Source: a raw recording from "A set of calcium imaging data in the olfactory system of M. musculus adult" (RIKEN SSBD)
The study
Two-photon GCaMP imaging in living adult mice of olfactory sensory neurons and of mitral/tufted cell dendrites in olfactory bulb glomeruli, under controlled nasal airflow and odor presentation. Series vary airflow rate, odor, dilution, and periodic versus continuous airflow.

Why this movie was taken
It is one trial of the increased-airflow series, not chosen for its content. The field is olfactory bulb glomeruli; mitral/tufted dendrites are inferred, and genotype and GCaMP variant are not given. Artificial sniffing is inferred at one cycle per 0.6 s. Airflow rates and stimulus times are not recorded; onset near 43 s is inferred from other sampled trials, and the end is unknown. Both panels show the same 509 x 24 µm strip (0.66 µm per pixel, enlarged 3x). Top: fluorescence in gray. Bottom: dF/F against the 36-41 s mean (black no change, red +30%, yellow +80%, white +150% or more, blue -25%, cyan -50%). There are 264 frames, 0.106 s apart, each a mean of 3 scans, covering 36.0-63.9 s of a 70 s recording. Blur, possible clipping, and lack of motion or bleaching correction limit interpretation.

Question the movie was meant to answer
Does GCaMP fluorescence in this strip change when nasal airflow is increased, and if so where, when and in which direction?

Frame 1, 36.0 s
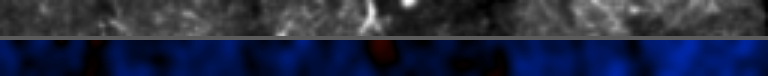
The strip crosses several olfactory bulb glomeruli, the neuropil knots where sensory axons sharing one odorant receptor excite the dendritic tufts of mitral and tufted cells. GCaMP is probably in those tufts, as the tangled fine processes, a brighter branching process that may be a thicker dendrite, and the darker gaps between glomeruli suggest. When glutamate depolarizes a tuft, calcium enters and GCaMP brightens, while periglomerular and other interneurons can hold the same tuft down. In other work, olfactory sensory neurons respond to mechanical pressure as well as odor, so airflow alone can drive or pattern glomeruli. The experiment will ask whether stronger airflow raises calcium, lowers it through inhibition, or does both in different glomeruli.

The system is now in its pre-stimulus state, presumably under rhythmic artificial sniffing. Calcium in most of the neuropil sits modestly below its own 36-41 s average, most clearly in the glomerular region at one end, with only a small patch beside the branching process slightly above it. Because that average includes this moment, the dip is not evidence of inhibition; it probably catches a trough of sniff-locked or spontaneous activity, though slight tissue movement or a drift in brightness could also contribute. One frame cannot separate these.

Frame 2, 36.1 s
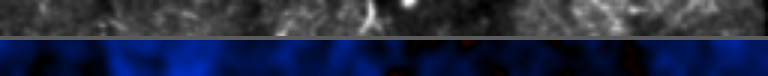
The glomeruli are still in their pre-stimulus state, and calcium shows no sustained change. The shallow dip below average has shifted between glomeruli: neuropil in one glomerular region, on the far side of the branching process from the previously lowest end, has fallen a little further, while that end has partly recovered toward its average. The small raised patch beside the branching process is gone, so it was probably not a lasting local response.

These 0.1 s differences cover only about one-sixth of the inferred sniff cycle. Glomeruli peaking at different sniff phases could produce such an exchange, but so could spontaneous tuft activity or noise. In the dimming glomerulus, bright points in the neuropil keep their positions, arguing against a large sideways shift there, though a slight focus change remains possible. Repetition at 0.6 s intervals would favour sniff-locked input; this single step cannot show it, and it gives no evidence of inhibition.

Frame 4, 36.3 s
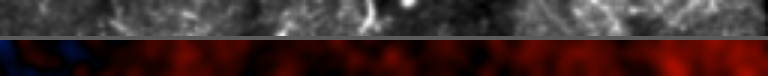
Mitral and tufted tufts in most of these glomeruli are now moving from below-average to modestly above-average calcium, a pre-stimulus upswing that probably follows one sniff-driven burst of sensory input. Glomeruli beyond the dark gap rise first, within about 0.1 s, while neuropil around the branching process and in the glomerulus that had dimmed is still near or below average. Those regions follow about one frame later. The end that was lowest at the start is now the highest, and the opposite end barely joins.

At first the rise stops sharply at the glomerular border, and fine processes keep their positions, which favours real activity with different delays in different glomeruli over movement of the whole field. The dark gap also brightens weakly later, so out-of-focus neuropil light or a slight focus change may contribute. The earlier exchange of dips now looks more like staggered phases of a shared fluctuation, but sniff-locking still needs repetition.

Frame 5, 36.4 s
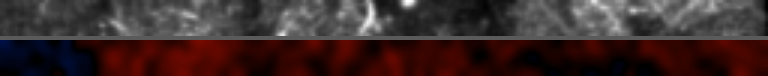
The early-rising glomeruli beyond the dark gap are now past their small calcium peak, while the glomerulus nearer the opposite end is still gaining. In the early group, mitral and tufted tufts fall from clearly above average back toward it. Meanwhile the later glomerulus becomes more uniformly raised, and its far neighbour stays below average across a fairly sharp boundary. The order of rise is thus repeated in the order of decline, as expected if glomeruli receive sensory drive at different phases of one sniff, or if their tufts are released from local inhibition at different times.

The fall is fast. Calcium clearance and GCaMP unbinding usually take longer than 0.1 s to finish, so noise or a slight focus change may add to it, although the fine processes stay in place. Opposite changes in separate glomeruli argue against a uniform brightness drift. This remains a small pre-stimulus fluctuation, and one cycle has yet to repeat.

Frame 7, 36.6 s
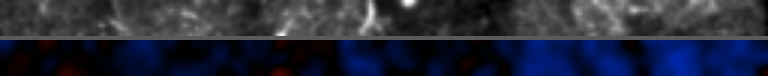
Calcium in the mitral and tufted tufts has now swung back into a trough, completing what looks like one pre-stimulus cycle. Glomeruli beyond the dark gap, which rose first, also drop below average first, within about 0.1 s. Neuropil on the other side, around and past the branching process, stays raised for one more frame before falling to slightly below average. The far end glomerulus recovers from its dip to near average while the others decline, so it is probably out of phase or only weakly coupled to the rest.

The low state at 36.0 s, deepest in the same end glomeruli, has returned after about 0.6 s. This is the first support for activity locked to the artificial sniff: sensory drive probably wanes between inhalations, and local inhibition may hasten the fall. Repetition alone does not settle this, because rhythmic tissue movement could recur too. Falling below a cycle-averaged baseline still does not demonstrate inhibition.

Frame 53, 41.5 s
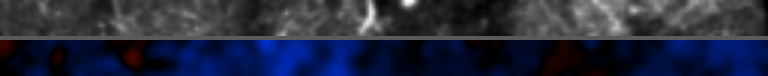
The mitral and tufted tufts are still in the same rhythmic pre-stimulus state after about five seconds, with no lasting rise or fall in calcium across a whole glomerulus. The rhythm repeats every 0.60 s and swings about 8-12% to either side of average. Tufts beyond the dark gap rise first; those around the branching process and in the glomerulus nearer the opposite end follow about 0.1 s later, with no resolvable delay between those two.

This preserved order strengthens the case for sniff-locked drive. Glomeruli probably differ in when their sensory axons are activated and in how local inhibition shapes their tufts; in other work, the spread of mitral and tufted latencies after one inhalation exceeds that of their sensory input (PMC6597857). Sideways tissue movement at the sniff rhythm is only about 0.1 µm, so it is unlikely to drive the signal, though movement in depth remains possible. The far end glomerulus joins late and by only about 2%, beneath slower fluctuations of its own, so weak coupling and a phase lag both fit. In the last half second a fine branched process has begun to brighten alone at the edge of the glomerulus nearer the opposite end, probably one dendrite's spontaneous activity. A response to stronger airflow must now exceed these fluctuations.

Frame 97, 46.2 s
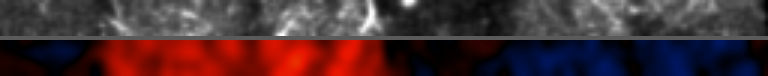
Mitral and tufted tufts in two neighbouring glomerular regions, the one beside the branching process and the one nearer the opposite end, have jumped to a higher calcium state, consistent with a response to increased airflow. The rise starts on one sniff at about 43.4 s and within 0.3 s reaches about 40% above average beside the process and 55% in its neighbour. The cycle-averaged gain has since fallen by a third beside the process and by half in the neighbour, so by 46.2 s the two are about equal, with troughs of 11-14% and peaks near 36%.

The rhythm rides on this elevation, with a larger swing at first. Glomeruli beyond the dark gap still rise about 0.1 s earlier and also gain, but only 5-8% averaged over a cycle, mainly in the first two to three seconds; the far end glomerulus rises little beyond its own slow fluctuations. Stronger flow probably drives receptor-specific sensory axons harder, through mechanosensitivity or more trace odorant, and calcium may summate between sniffs; adaptation or growing inhibition could explain the early fading. Sharp glomerular borders and fine processes that brighten in place argue against focus drift alone. Before the jump, from about 41 s, the fine branched process at the edge of the glomerulus nearer the opposite end brightened alone, so that activity was probably one cell's own and not part of the airflow response.

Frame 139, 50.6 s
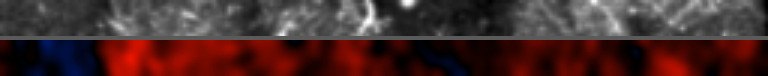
Mitral and tufted tufts in the two responding glomerular regions still hold extra calcium, but the response has weakened and is now uneven. From about equal gains near 25% at 46.2 s, the cycle average fell by about 48.5 s to near 15% in the region nearer the opposite end and 9% beside the branching process, then levelled off. In the present cycles the first peaks at 25-31% and never returns to average, while the second peaks at 15-19% and falls almost to average between sniffs.

Part of the difference comes from one cell. Since about 49.5 s the fine branched process at the edge of the region nearer the opposite end has brightened again, in the same shape as at 41 s, while the rest of that glomerulus holds near 15-17%; the repeat favours the cell's own activity over a new airflow response. Glomeruli beyond the dark gap still rise first but have lost their small gain, and the far end glomerulus stays near average. A gain that levels off suggests continuing drive more than leftover indicator decay. Sensory axons may be adapting, or presynaptic inhibition may be cutting their glutamate release; in other work GABA-B receptor block enlarges inhalation-linked glutamate signals without changing their timing (PMC8578712). The airflow offset is unknown.

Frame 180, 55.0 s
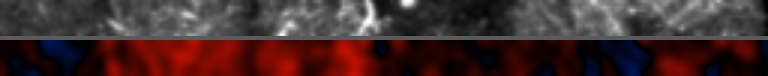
Mitral and tufted tufts in the two responding glomerular regions have now lost most of their sustained calcium gain, while sniff-by-sniff activity persists. Cycle averages are down to about 5-8% in both. The region nearer the opposite end peaks at about 15% and then dips slightly below average; the one beside the branching process also peaks near 15%, after touching or passing below average around 54 s, and its trough now settles near average. The greater loss beside that process at 50.6 s therefore does not hold as a lasting difference, partly because the fine branched process in the neighbouring glomerulus fell quiet again after about 52 s.

Calcium now has time to clear between sniffs, probably because sensory axons deliver less glutamate after adaptation, presynaptic inhibition or a return to baseline airflow. Glomeruli beyond the dark gap still fall and recover first, swinging to both sides of average, so sniff timing is preserved. The far end glomerulus remains slightly below average through most of the cycle; weak inhibition is possible, but so is its own slow fluctuation, bleaching or slow tissue drift, which has reached roughly half a micrometre.

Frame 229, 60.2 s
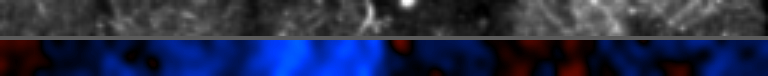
Mitral and tufted tufts in the two responding regions have passed abruptly from leftover gain to a calcium undershoot. The sniff near 55.4 s is the first weak one beyond the dark gap, and within about a second the cycle average falls below the pre-stimulus level in most glomeruli. Beside the branching process it sinks to about 18-22% below average and stays low through the whole cycle. The region nearer the opposite end falls by less than 10%, about as much as glomeruli beyond the gap (7-15%), although its earlier gain was at least as large. The dip therefore does not simply follow earlier activity. A drop in airflow, and so in shared sensory drive, would fit this sudden, wide fall, with inhibition, depressed transmitter release or slow after-hyperpolarization perhaps adding to it beside the process; the offset time is unknown.

Sniffing evidently continues, since glomeruli beyond the dark gap still rise first, but the calcium swing in the two responding regions has roughly halved. Tissue position changes by less than 0.3 µm across the fall and fine processes stay sharp, which argues against a sudden displacement, though a small focus change remains possible. The far end glomerulus rose 5-10% at about 57-59 s before returning near average, and the fine branched process beside it brightened a third time from about 56.5 s. Both point to local activity rather than uniform bleaching.

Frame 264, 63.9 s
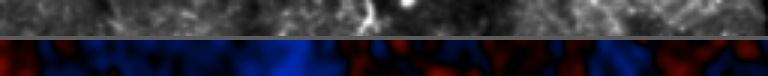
Mitral and tufted tufts in the two formerly responding regions remain mostly in their calcium undershoot, but the one beside the branching process now recovers further on each sniff. Its cycle average has risen from about 22-24% below average near 60.5-61 s to about 17% below; troughs still reach 20-25% below, while peaks come to within about 10-13%. In the latest upswing, the part next to that process just reaches average as the rest stays low. This last gain spans about 0.2 s, arrives when the next sniff is due and includes the process itself, so returning sensory drive is likely, though a spontaneous dendritic event or slight tissue movement could add to it. The region nearer the opposite end has instead settled slightly lower, about 12% below average, as its fine branched process fell quiet by about 61 s.

Glomeruli beyond the dark gap still reach peak and trough about 0.1 s earlier, so sniff timing outlasts both the gain and the undershoot; they too average 4-10% below their pre-stimulus level. The far end glomerulus is near average, arguing against uniform bleaching. Reduced airflow would fit this shared low state, and slowly lifting synaptic depression, presynaptic inhibition or after-hyperpolarization could explain its extra depth beside the process. This trial therefore shows a strong rise in two regions that fades, followed by a wider dip, but cannot prove inhibition.

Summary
In each glomerulus, sensory axons sharing one odorant receptor excite mitral and tufted cell tufts, whose calcium GCaMP probably reports. From 36.0 to about 43.3 s the tufts showed a small calcium rhythm of 0.60 s per cycle, about 8-12% to either side of average in most glomeruli. Glomeruli beyond the dark gap led those around the branching process by about 0.1 s, as expected for sniff-driven input.

At about 43.4 s calcium jumped within 0.3 s in two neighbouring regions, peaking by 44.2 s near 46% beside the branching process and 58% in the region nearer the opposite end. Glomeruli beyond the gap gained only 5-8% for two to three seconds. Averaged over each cycle, the main gain fell to a third or less by 48.5 s, then declined slowly until about 55.4 s. Calcium next dropped below the pre-stimulus level within about 1 s in most glomeruli: to about 20% below beside the process, and about 5-15% elsewhere. The region beside the process was lowest near 60-61 s and had only partly recovered by 63.9 s. The rhythm kept its timing throughout, but its swing roughly halved in the two responding regions after 55.4 s. Separately, a fine branched process in the region nearer the opposite end brightened alone at about 41-43, 49.5-52 and 56.5-60.5 s.

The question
Partly. GCaMP fluorescence changes at about 43.4 s, matching the inferred onset. It rises strongly in two neighbouring regions, weakly and briefly beyond the dark gap, and not clearly at the far end. The rise fades while sniffing continues, then from 55.4 s gives way to a dip in most glomeruli, deepest beside the branching process. Unrecorded airflow times, a single trial and uncorrected movement leave cause and inhibition unproven. The abrupt, shared fall suggests, but does not show, that airflow ended then; if so, the earlier fading was adaptation or inhibition during the stimulus.

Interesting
1. The undershoot starts abruptly, spreads to most glomeruli and does not scale with the earlier gain. This favours an offset event, such as lost sensory drive, over slow depression alone. In-plane position and sharpness show no matching jump, though a small focus change is possible. Confidence is moderate. Record airflow, vary its duration, and image with a calcium-insensitive reference label.

2. The gain fades within about 5 s to a plateau, while sniff timing is unchanged. Sensory axons may adapt, or presynaptic inhibition may limit glutamate release; in other work GABA-B block changes the size but not the timing of inhalation-linked glutamate signals (PMC8578712). There, suppression of mitral and tufted cells survived that block, so presynaptic GABA-B inhibition is a weaker candidate for the dip. Confidence in the fading is high, in the mechanism low. Image axons and tufts together, and block GABA-B receptors.

3. Glomeruli that lead the sniff rhythm gain little, while two later ones respond strongly. Receptor-specific mechanosensitivity, trace odorants or local inhibition could separate timing from gain. Confidence is high for the lag here and low for any general rule. Map many glomeruli at several flow rates with filtered air, and repeat with olfactory transduction disabled.

4. The branched process brightens three times for 2-4 s, about 8 s apart, with the same shape before, during and after the airflow response. It is probably one cell's spontaneous activity. Confidence is high for the events and low for the cell type. Record longer without airflow changes and label single cells.

